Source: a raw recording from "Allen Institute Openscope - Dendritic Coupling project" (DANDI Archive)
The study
Awake head-fixed mice, free to run on a wheel, watch Gabor-patch sequences and natural movies to which they were habituated and whose patterns are violated in later sessions. A dual-beam two-photon mesoscope records two depths of a visual cortical area at once.

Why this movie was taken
One of many sessions collected to compare apical dendrites with somata; this excerpt was not chosen for its content and may be uneventful. Female mouse 621603, Rbp4-Cre;Camk2a-tTA;Ai93, 168 days old, lateromedial visual area; GCaMP6f in layer 5 pyramidal neurons brightens when calcium rises. Left: nominal depth 20 µm, aimed at apical dendrites. Right: 355 µm, aimed at cell bodies. Bright cells can ghost at the same spot in the other panel. Movies: 'Touch of Evil' reversed then forward 0.8-9.8 s, reversed 10.8-19.8 s; 'flower' reversed 20.8-29.8 s; 'Touch of Evil' forward then reversed 30.8-39.8 s; 'worms' forward then reversed from 40.8 s; 1 s blanks between. Recorded running: mainly about 24-33 s, peak 2.2 s mean 15 cm/s; otherwise about 0-1. Clip 0-44.41 s, 160 frames about 0.28 s apart, each averaging 3 raw frames (10.7 Hz). Motion-corrected and denoised by the authors; fixed contrast set separately per panel, gamma 0.7, borders trimmed, shrunk. Scale not recorded; orientation may be rotated or mirrored.

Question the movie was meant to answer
Does coupling between apical dendrites and somata depend on how well visual input matches predictions, and how does activity in each plane vary during the movies?

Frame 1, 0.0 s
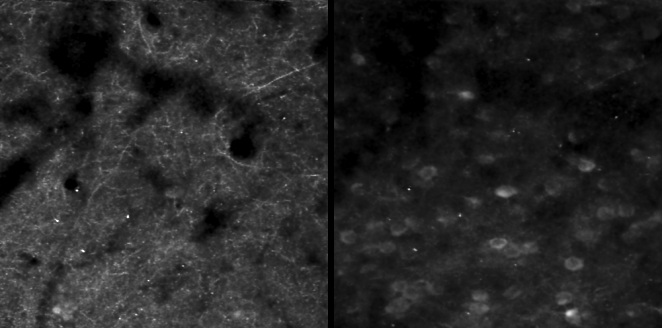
These are layer 5 pyramidal neurons, seen at two levels of the same cortical column. Their cell bodies lie in the deep plane, and each sends an apical dendrite toward the surface, where it branches into a tuft in layer 1. In other work, tufts receive largely feedback and modulatory input, while basal and perisomatic dendrites receive more feedforward drive. Back-propagating spikes and dendritic calcium spikes can link the two ends. The experiment asks whether that link changes when visual input departs from what the mouse has learned. GCaMP6f reports calcium, an indirect and slower readout of spiking at the soma and of electrical events in dendrites.

The clip opens in a blank before the first movie, with the mouse almost still. Near the surface, fine, beaded processes form a dense mesh, interrupted by unlabelled blood vessels. Many somata below appear as dim rings because the indicator fills cytoplasm but is largely kept out of the nucleus. A few are brighter or more filled, which could mean recent spiking, high expression or an off-centre optical section; one frame cannot separate these. Nor does it show which tuft branches belong to which somata, and shared spots may be ghosts between planes.

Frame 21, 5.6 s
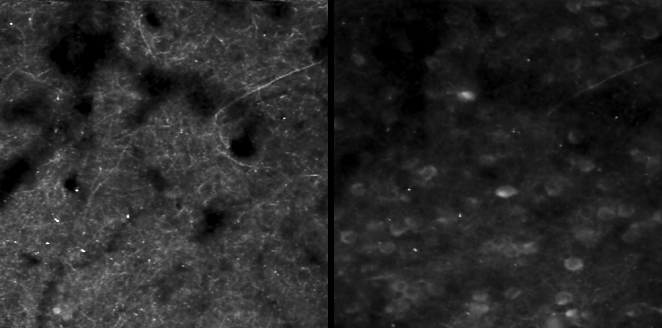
With the mouse still almost motionless and the first movie playing since 0.8 s, activity is sparse and brief. Individual layer 5 cells and dendrites take turns while most of the population stays dim. Two somata flare by 2.0 s, one already fading and the other largely decayed by 2.8 s, probably after short spike bursts.

A long apical-tuft branch then loads with calcium, rising steeply at 2.8 s, strongest at 3.1–3.6 s, and nearly back to baseline by 4.7 s. Staying up that long suggests repeated back-propagating spikes or a dendritic calcium spike rather than one spike. The process curving around the vessel stays at its resting level throughout, so it may belong to another cell. The branch's streak among the somata is a ghost and says nothing about the parent. One small soma does rise with the branch, peaking at 3.1 s, but it then stays raised through 5.6 s while the branch empties, so shared timing alone does not make it the parent. At 4.7 s, short segments elsewhere light up briefly, either local events or pieces of branches crossing the plane.

Two somata that were bright at the start have faded, so their brightness was at least partly activity. Nothing here ties any event to the movie.

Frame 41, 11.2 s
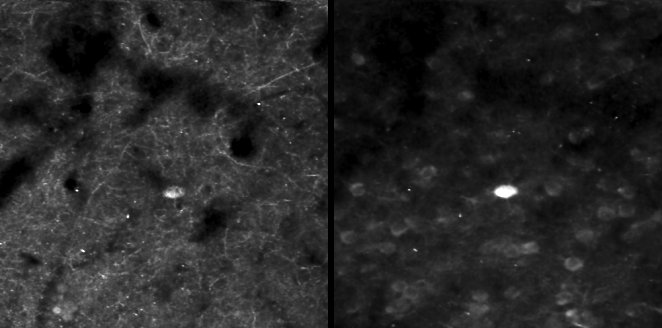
Activity in this layer 5 population stays sparse, with each soma following its own time course. The soma that rose with the long branch peaks again near 6.4 s and dims gradually by 10.3 s. Other cells here lose most of their calcium signal within a second, so tapering spiking probably sustains it. An elongated, already bright soma fires in steps at 7.0 and 8.1–8.4 s, and a neighbour flares at 8.4 s and is mostly dim by 9.2 s, like a brief burst. The elongated soma then surges at 10.9–11.2 s. The second movie began at 10.8 s, so this could be an onset response, but one event cannot show that, and a few other somata had already brightened at 10.6 s in the blank. Its twin near the surface is a ghost, not tuft activity.

Tuft segments light in scattered groups at 6.4 s and, at mostly different sites, at 8.4 s, fading within a second. Shared timing could mean branches of one tuft invaded by the same spike, or coincident inputs to several cells. The 8.4 s overlap with the somatic flares does not establish coupling. The long tuft branch stays at rest throughout.

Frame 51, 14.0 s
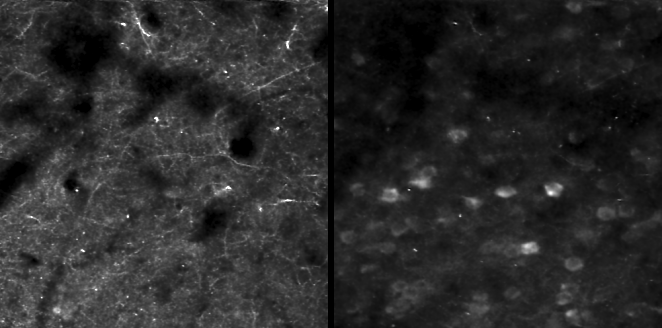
The layer 5 population shifts from isolated events to brief co-activation, with two groups active about two seconds apart. At 11.7 s, three quiet somata brighten together while several widely scattered tuft segments light up; both somata and segments are fading at 12.0 s and largely dim by 12.6 s. The segments' matched rise and fall fits branches of one tuft sharing a spike, or several cells driven at once. A different group builds from 13.4 s, and by 14.0 s at least five somata are raised alongside a new set of tuft segments. One soma from the first group brightens again, more weakly, so membership changes but is not exclusive.

Somatic and tuft activity therefore coincide twice here, but parentage is unknown, so this could be true coupling or shared network drive. With the mouse almost still, running is an unlikely cause; movie content or spontaneous drive remain possible. The elongated soma brightest at 11.2 s dims by 11.7 s, rebounds at 12.0 s with the first co-activation, and then decays to rest by 14.0 s, so it probably fired a second burst.

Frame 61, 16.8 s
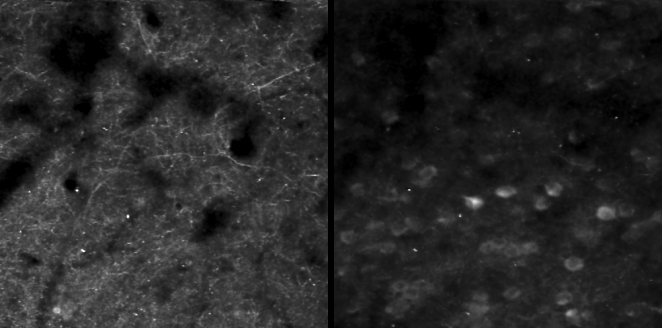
The coordinated episode reaches its peak and then breaks up, and the layer 5 cells return to firing one after another. The tuft segments active at 14.0 s have mostly faded by 14.5 s. A different long dendrite, running horizontally just below the round vessel, then loads with calcium: it rises at 14.5 s, is intense from 14.8 to 15.4 s, and is near baseline by 15.9 s. It lights along its whole length with a short spur at the vessel, as one dendrite sharing a spike train or a dendritic calcium spike would. The upper long branch that loaded at 2.8–3.6 s stays at rest, so the two were not engaged together.

Three somata are strong in step with it at 14.8 s. One flares and is already much dimmer at 15.4 s, while the other two, raised since about 13.4–14.0 s, stay bright as long as the dendrite does. Any of them could be its parent, or all could share drive. Another soma peaks at 16.2 s, filling its tapering proximal dendrite, and is falling by 16.8 s; its surface patch is a ghost. The tufts are then largely quiet although several somata remain raised, so activity in the two planes does not always match.

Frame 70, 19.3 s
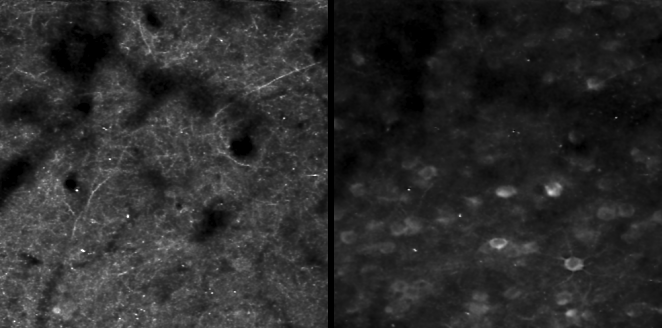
The layer 5 population passes through a lull and then recruits a partly new group of cells. The soma that peaked at 16.2 s and two of its raised neighbours dim sharply by 17.3 s and stay low, consistent with spiking having stopped and the indicator relaxing. The elongated cell that surged at 11.2 s now holds almost constant brightness, well above most neighbours. It has settled to the same level it had before its bursts, which suggests a bright resting signal more than continued spiking.

From 18.7–19.0 s, a cell last active in the first second of the clip flares as a nucleus-free ring, while another climbs through 19.3 s. By then a third soma has also brightened, and a fourth shows fine dendrites radiating from its body, probably as calcium rises in them too. Near the surface, a forked branch begins to brighten at 19.3 s. The second movie is still playing, so this is not an offset response.

The horizontal dendrite that loaded at 14.8 s has been back at rest since about 16.5 s, so the tuft was quiet through the lull.

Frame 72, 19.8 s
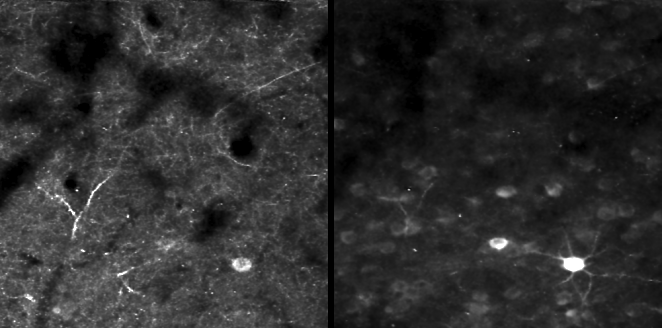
One layer 5 neuron fires what is probably a strong burst, the most intense event so far, while several tuft segments light up. The cell that showed fine dendrites at 19.3 s brightens steeply through 19.6 s. By 19.8 s its soma is at the display limit, hiding the nucleus, and calcium has risen along dendrites radiating on all sides, as expected if back-propagating spikes invade them. A second soma climbs with it, while a third that was raised at 19.3 s dims, so the recruitment is selective.

Near the surface, the forked branch jumps by 19.6 s, together with a smaller branched segment and a beaded cluster some distance away. This makes a focus shift an unlikely explanation for the fork. Shared timing fits a single tuft engaged by the burst, perhaps with a dendritic calcium spike, but two somata rose and parentage is untraced. The ring near the surface and the fork among the somata are ghosts. The rise began before the movie ended, so it is not an offset response.

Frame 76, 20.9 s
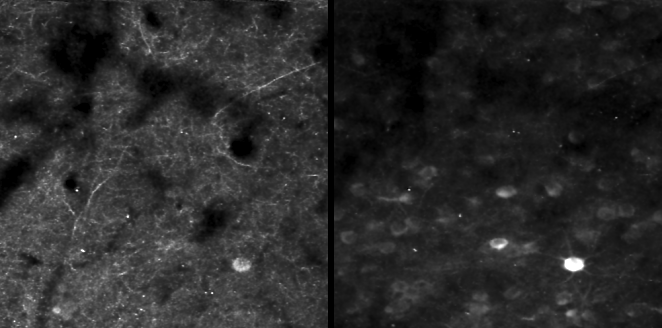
The burst is ending in the blank between movies, and calcium clears from the thin dendrites before it clears from the cell body. The fine processes around the brightest soma shrink to faint stubs by 20.9 s, while the soma stays at the display limit. Its surface ghost, less saturated than the soma itself, has dimmed by about a third by then, so somatic calcium is falling, but slowly. Thin dendrites probably clear calcium faster because they have more membrane per volume.

In the tuft, the fork, smaller branched segment and beaded cluster decline together by 20.4 s. The fork then rebounds in both arms and its stem at 20.7 s before dimming at 20.9 s. The bursting soma's ghost and the partner soma rebound in that same frame while the surrounding mesh stays level, so this is probably one more round of spiking rather than a focus shift. The shared rebound supports a link between this tuft and one of these two somata, without tracing it.

Another deep cell, with one long sideways process, is raised from about 20.1 s through 20.7 s and dims by 20.9 s. It has no surface counterpart, so it is not a ghost, and it was active with no movie playing. The flower movie began at 20.8 s, too recently to judge a response.

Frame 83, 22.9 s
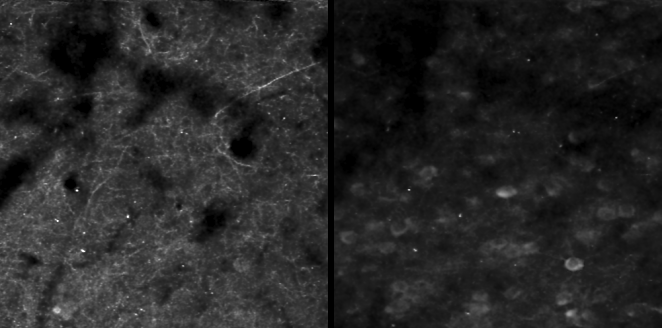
The deep cells wind down while the tuft fires separately. The strongly bursting soma falls from the display limit at 20.9 s to a moderate ring around its nucleus by 22.9 s, and its radiating dendrites fade with it. Its co-active partner is almost back in the background by 22.6 s. Both declines are smooth, so spiking has probably stopped or become sparse, and the indicator and calcium clearance set the pace.

At 21.8 s the upper long tuft branch, last active at 2.8–4.2 s, loads abruptly along with a cluster of scattered segments beyond it. The cluster has faded by 22.3 s and the branch is much weaker, so this event is shorter than its first. The stretch curving around the vessel again stays at rest, as expected if it is a separate process. The small soma that rose with the branch at 3.1 s is silent now, which makes it an unlikely parent, and no other deep soma flares strongly with it. In primary visual cortex, tuft events without a somatic event are rare, about 1.4% [PMC6974354], so the parent most likely lies outside the imaged plane, although a purely dendritic event is possible. It comes a second into the flower movie and before the main running bout, but one event cannot show a visual response.

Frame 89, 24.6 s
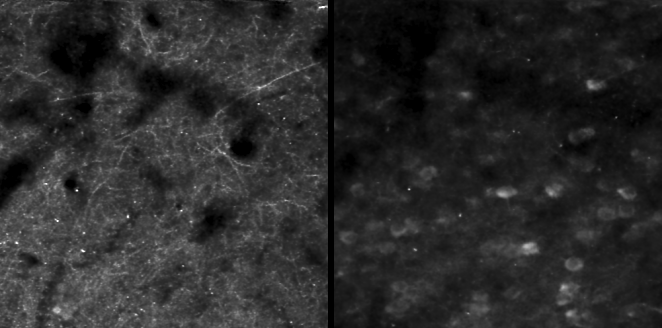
The layer 5 population moves from near quiet to broad recruitment about when the recorded running bout begins. First, one cell fires alone: its soma and a tapering process brighten from 23.2 s, peak near 23.5–23.7 s and fade by 24.6 s. It is the small soma that was active at 3.1 and 6.4 s. From 24.0 s other somata join in steps, two faintly at first, then more strongly at 24.3 s with another that flares abruptly. By 24.6 s at least five are raised, while the earlier bursting soma keeps dimming.

The tuft responds little so far: a branched segment beside the round vessel and a few others are only faintly raised at 24.6 s, after the first somata rose. At this sampling that order cannot show that spikes invaded the tuft.

In other work, running raises arousal and increases the visual responses of pyramidal cells, although whether disinhibition accounts for this is disputed [PMC5030095]. Running is therefore a plausible cause, but the first somata rise at or before the recorded start and movie content could also contribute. Running can shift focus too, although the elongated resting-bright soma barely changes, which favours real calcium rises in most of these cells.

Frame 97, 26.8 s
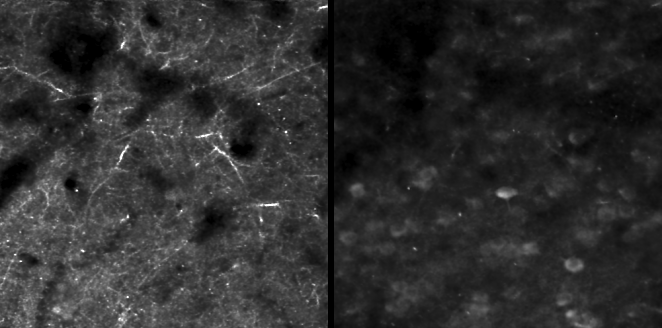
As running continues, activity shifts toward the tufts, while most deep cells fall quiet. The somata recruited at 24.6 s have largely dimmed by 25.4 s, so running did not bring sustained firing to all of them. By 25.4 s many separate tuft segments are bright. Those near the upper vessels stay bright through 26.0 s, whereas the oblique segment beside the round vessel and a branch below it weaken by 25.7 s. These different time courses suggest more than one parent cell, though calcium handling can also differ within one tuft.

One deep soma flares at 25.7 s, peaks around 26.0 s and is falling by 26.5 s. It peaks after the tuft onset, but GCaMP6f's slow rise and unknown parentage prevent reading this as tuft-driven spiking.

At 26.8 s a second, mostly different set of segments lights up, with no comparable somatic flare. The oblique segment and lower branch brighten together again, so they may share a tuft. This mismatch could reflect local dendritic events or parent somata outside the plane; running, the flower movie or both could contribute.

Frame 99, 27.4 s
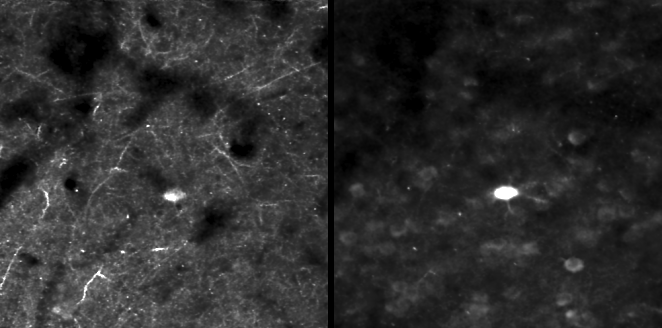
One layer 5 neuron fires what is probably a strong burst while tuft activity passes to another set of branches. Its elongated soma, the one that surged at 11.2 s and has since rested at a moderate level, brightens steeply by 27.1 s and reaches the display limit by 27.4 s. Calcium also becomes visible in thin dendrites below and beside it, consistent with back-propagating spikes invading them. The matching surface patch is its ghost.

Near the surface, the oblique segment and lower branch fade to weak traces by 27.4 s. This ends their second shared episode, after the one centred on 25.4 s, and modestly supports one tuft. A curved segment and a forked branch elsewhere rise at 27.1 s and stay bright, overlapping the somatic surge. They were dark during this soma's bursts at 8.4 and 11.2 s, so they need not be its own; a different parent or shared input would look the same.

Most other somata change little, so the running bout, with the flower movie still playing, is not driving the population uniformly.

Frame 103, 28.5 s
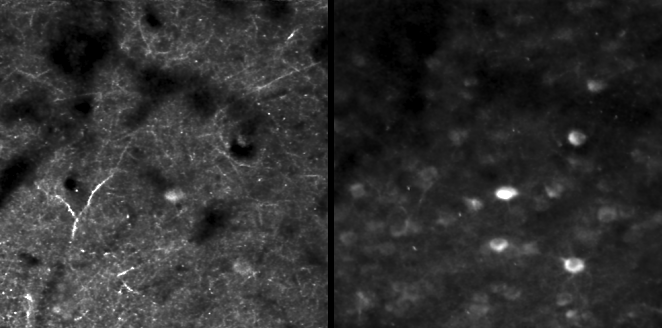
The strong burst subsides as a second wave of layer 5 cells joins in, including the neuron that burst at 19.8 s. The elongated soma's thin dendrites fade by 27.9 s while its body stays at the display limit. Its surface ghost dims steadily, so somatic calcium is already falling. An upper soma flares by 27.7 s, holds through 28.2 s and is dimming by 28.5 s; a small tapering neighbour rises and fades alongside it. Between 28.2 and 28.5 s, at least four more somata brighten, among them the ring-shaped burster of 19.8 s and its partner.

In the tuft, the branches active at 27.4 s are nearly gone by 27.9 s. The same Y-shaped fork that lit at 19.6–20.7 s then reloads, rising at 28.2 s in both arms and stem and peaking at 28.5 s, with the same small branched segment and beaded cluster. This tuft set has therefore been active twice, each time with the same two somata. It is already strong at 28.2 s, when the burster has only begun to brighten and the partner has barely moved. That could mean a dendritic lead, or simply faster calcium signals in thin branches. The glow inside the round vessel is the upper soma's ghost.

This second co-activation during running fits arousal-related recruitment, but the flower movie could also drive it.

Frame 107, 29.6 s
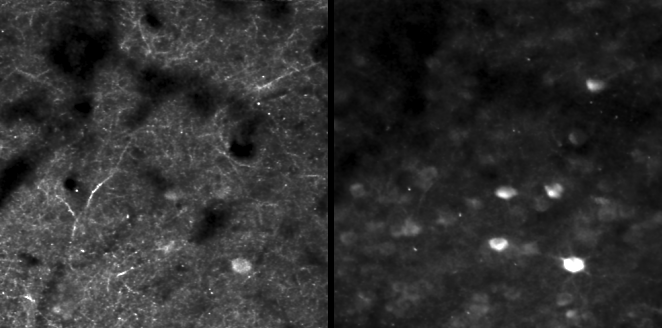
Layer 5 firing narrows to a few cells as the neuron that burst at 19.8 s builds toward another strong burst, with the fork still loaded. This lower soma, already showing stubby dendrites, climbs from 28.5 s and jumps at 29.6 s. Calcium hides its nucleus and spreads further into dendrites on several sides, consistent with renewed spiking that invades them. Its surface ghost jumps too, so the rise is real. Its partner brightens by 28.8 s and holds, suggesting continued spikes, while the uppermost soma dips and then rises from 29.3 s. The upper soma that flared earlier and the elongated burster decline, so active cells are being exchanged.

In the tuft, the fork loses part of its calcium at 28.8 s but then stays raised through 29.6 s. The right arm drops most and reloads at 29.0 s, while the stem and left arm hold lower, steadier levels; its beaded companion also stays up. Sustained loading of one tuft alongside sustained firing of the same two somata strengthens the case that one of them is its parent. The small difference between arms could reflect local input, unequal clearance or a slight focus change. Running and the flower movie both continue, so neither can be singled out.

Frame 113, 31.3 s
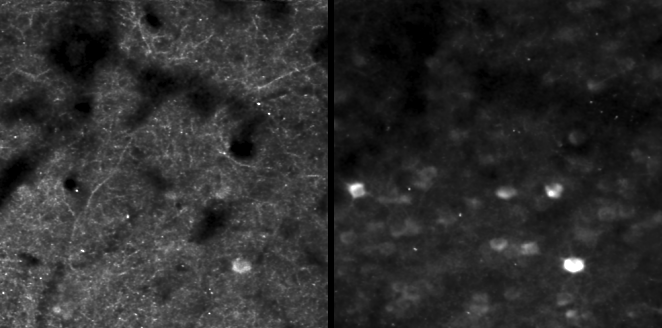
The layer 5 population winds down through the blank, then recruits other cells as the fourth movie starts. The strongly bursting soma's surface ghost peaks at 29.9–30.2 s, rises slightly again at 30.7 s and then dims, while its thin dendrites retreat, suggesting that spiking continued into the blank before slackening. Its partner and the uppermost soma also fade.

In the tuft, the fork follows much the same course. The left arm and stem reload at 29.9 s while the right arm holds, and by 30.2 s the right arm and stem have dimmed sharply, the left arm less. At 30.7 s the left arm flickers and the beaded cluster reloads as the soma's ghost rises again. Over the whole recording the three parts of the fork rise and fall nearly together, which fits one dendrite with modest local differences.

Among the somata, the cell with a long sideways process that was raised around 20.4 s appears again as an elongated band from 30.2 s and fades by 31.3 s. A squarish cell brightens at 31.0 s and jumps at 31.3 s, and the neighbour of the fading partner also rises. These follow movie onset at 30.8 s, so a visual response is possible, but running continues and one trial cannot establish it.

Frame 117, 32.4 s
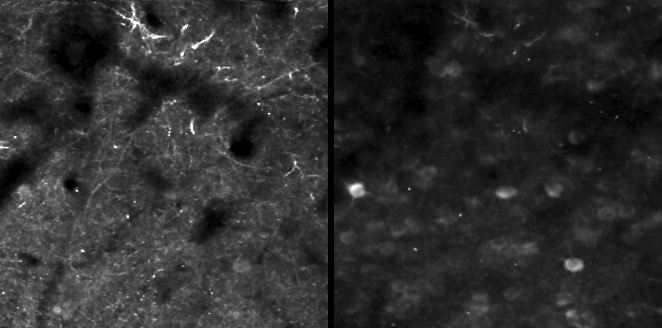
The tuft becomes strongly active while most deep somata wind down. By 31.8 s, a branched dendrite beside the upper vessels, nearby oblique segments and a short isolated segment farther down load with calcium, and they stay strong or intensify through 32.4 s. Their overlapping, sustained rise suggests dendritic calcium spikes or repeated invading spikes; because they reach their plateaus at different times, more than one dendrite is probably involved. By 32.4 s a second, widely scattered set joins, including a forked segment beyond the round vessel. The surrounding mesh barely changes, so a focus shift is unlikely; the matching streaks among the somata are ghosts.

Below, a rectangular cell peaks at 31.6 s and fades, and the earlier burster dims back to a ring. Two cells go the other way: the squarish soma that jumped at 31.3 s dips at 31.8 s and is bright again by 32.4 s, and a blurred upper soma brightens at 32.4 s with the second tuft set. The two planes therefore differ in strength rather than one being silent, and parents of the active tufts may be among these cells or outside the imaged plane. Movie onset and the end of the running bout overlap here, so neither can be credited.

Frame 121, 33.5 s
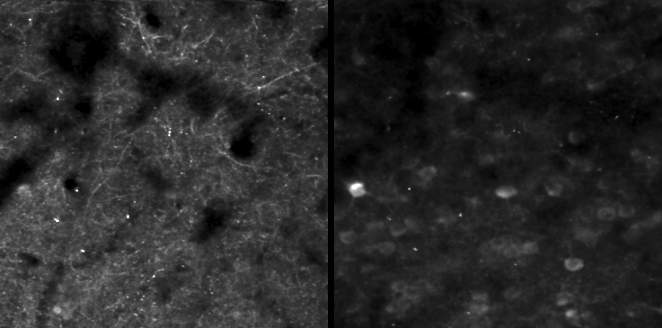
The widespread tuft event ends, and calcium drains from its two sets of segments at different rates. The second set, including the forked segment beyond the round vessel, dims by 32.7 s and is almost gone by 33.0 s, like a brief event. The first set, including the branched dendrite beside the upper vessels and the short isolated segment, declines smoothly and is still faintly raised at 33.5 s. This slower decay after longer loading supports two separate events, probably in different cells. The blurred upper soma fades alongside the brief set, but shared timing still does not establish parentage.

Below, one angular soma brightens further by 33.0 s with thin processes visible, and its surface ghost brightens too, consistent with renewed spiking. A small soma with a sideways process then appears faintly at 33.2 s and clearly at 33.5 s; with no surface counterpart, it is not a ghost. The tuft decline falls near the recorded end of running, but ordinary clearance would suffice.

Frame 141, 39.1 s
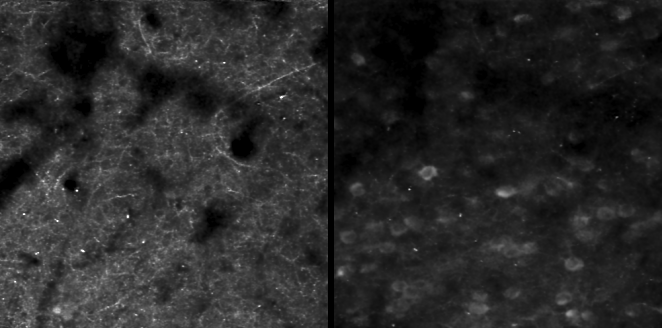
With the mouse almost still again, layer 5 activity returns to brief, mostly separate cell events, broken by one short co-activation across both planes. The small soma with a sideways process brightens further by 34.4 s and fades by 35.5 s, while the angular soma decays. At 36.0–36.3 s the angular soma surges again, its thin processes reappearing, probably from a second burst. A lower soma and one farther across the plane flare too, as tuft segments beside the deep-shaded vessel light up. These segments match no active soma's position, so they are not ghosts. By 37.1 s the flares and segments have largely gone, but parentage remains unknown.

Running is therefore not required for co-activation. If the movie's halves are equal, playback reversed near 35.3 s, but one event cannot show a response to that.

Later recruitment is weaker: upper somata peak around 38.0–38.3 s, and a ring-shaped soma that had been steady for the whole clip flares at 38.8 s and is already fading at 39.1 s. A few tuft segments light briefly at 38.5–38.8 s. One of them, a short horizontal segment, had also lit at 35.2 s and more weakly at 36.3 s, so it fires in brief pulses rather than staying loaded; it has no identifiable parent.

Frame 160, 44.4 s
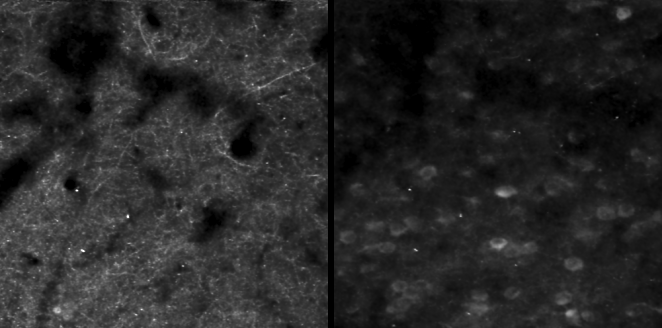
The layer 5 population produces one more strong co-activation across both planes, then returns to cells firing in turn. The ring-shaped soma that flared at 38.8 s is near rest by 39.9 s. In the blank, scattered tuft segments near the large vessels begin to light at 40.2–40.5 s. A lower soma starts to rise at 40.5 s and reaches the display limit at 40.8 s, probably after a spike burst, as more segments join. Activity therefore began before the fifth movie, so it is not purely an onset response. The segments lie far from that soma's position, so they are not its ghost. Those sampled stayed dark when the same soma burst at 2.0 and 36.0 s, and some lit before it here, which weakens the case that it is their parent. By 41.9 s the soma and most of these segments have dimmed.

Different tuft branches light at 41.9 and 42.2–42.7 s without a comparable somatic burst. The tuft is then quiet while several somata take turns: two peak around 43.3–43.6 s, and two others are bright at 44.4 s, one of them the partner of the 19.8 s burster. The fork stays dark with it, as it did when that partner fired in the first second. The planes thus sometimes coincide and sometimes diverge, but this clip cannot show coupling, or its dependence on prediction, without traced parents and repeated trials.

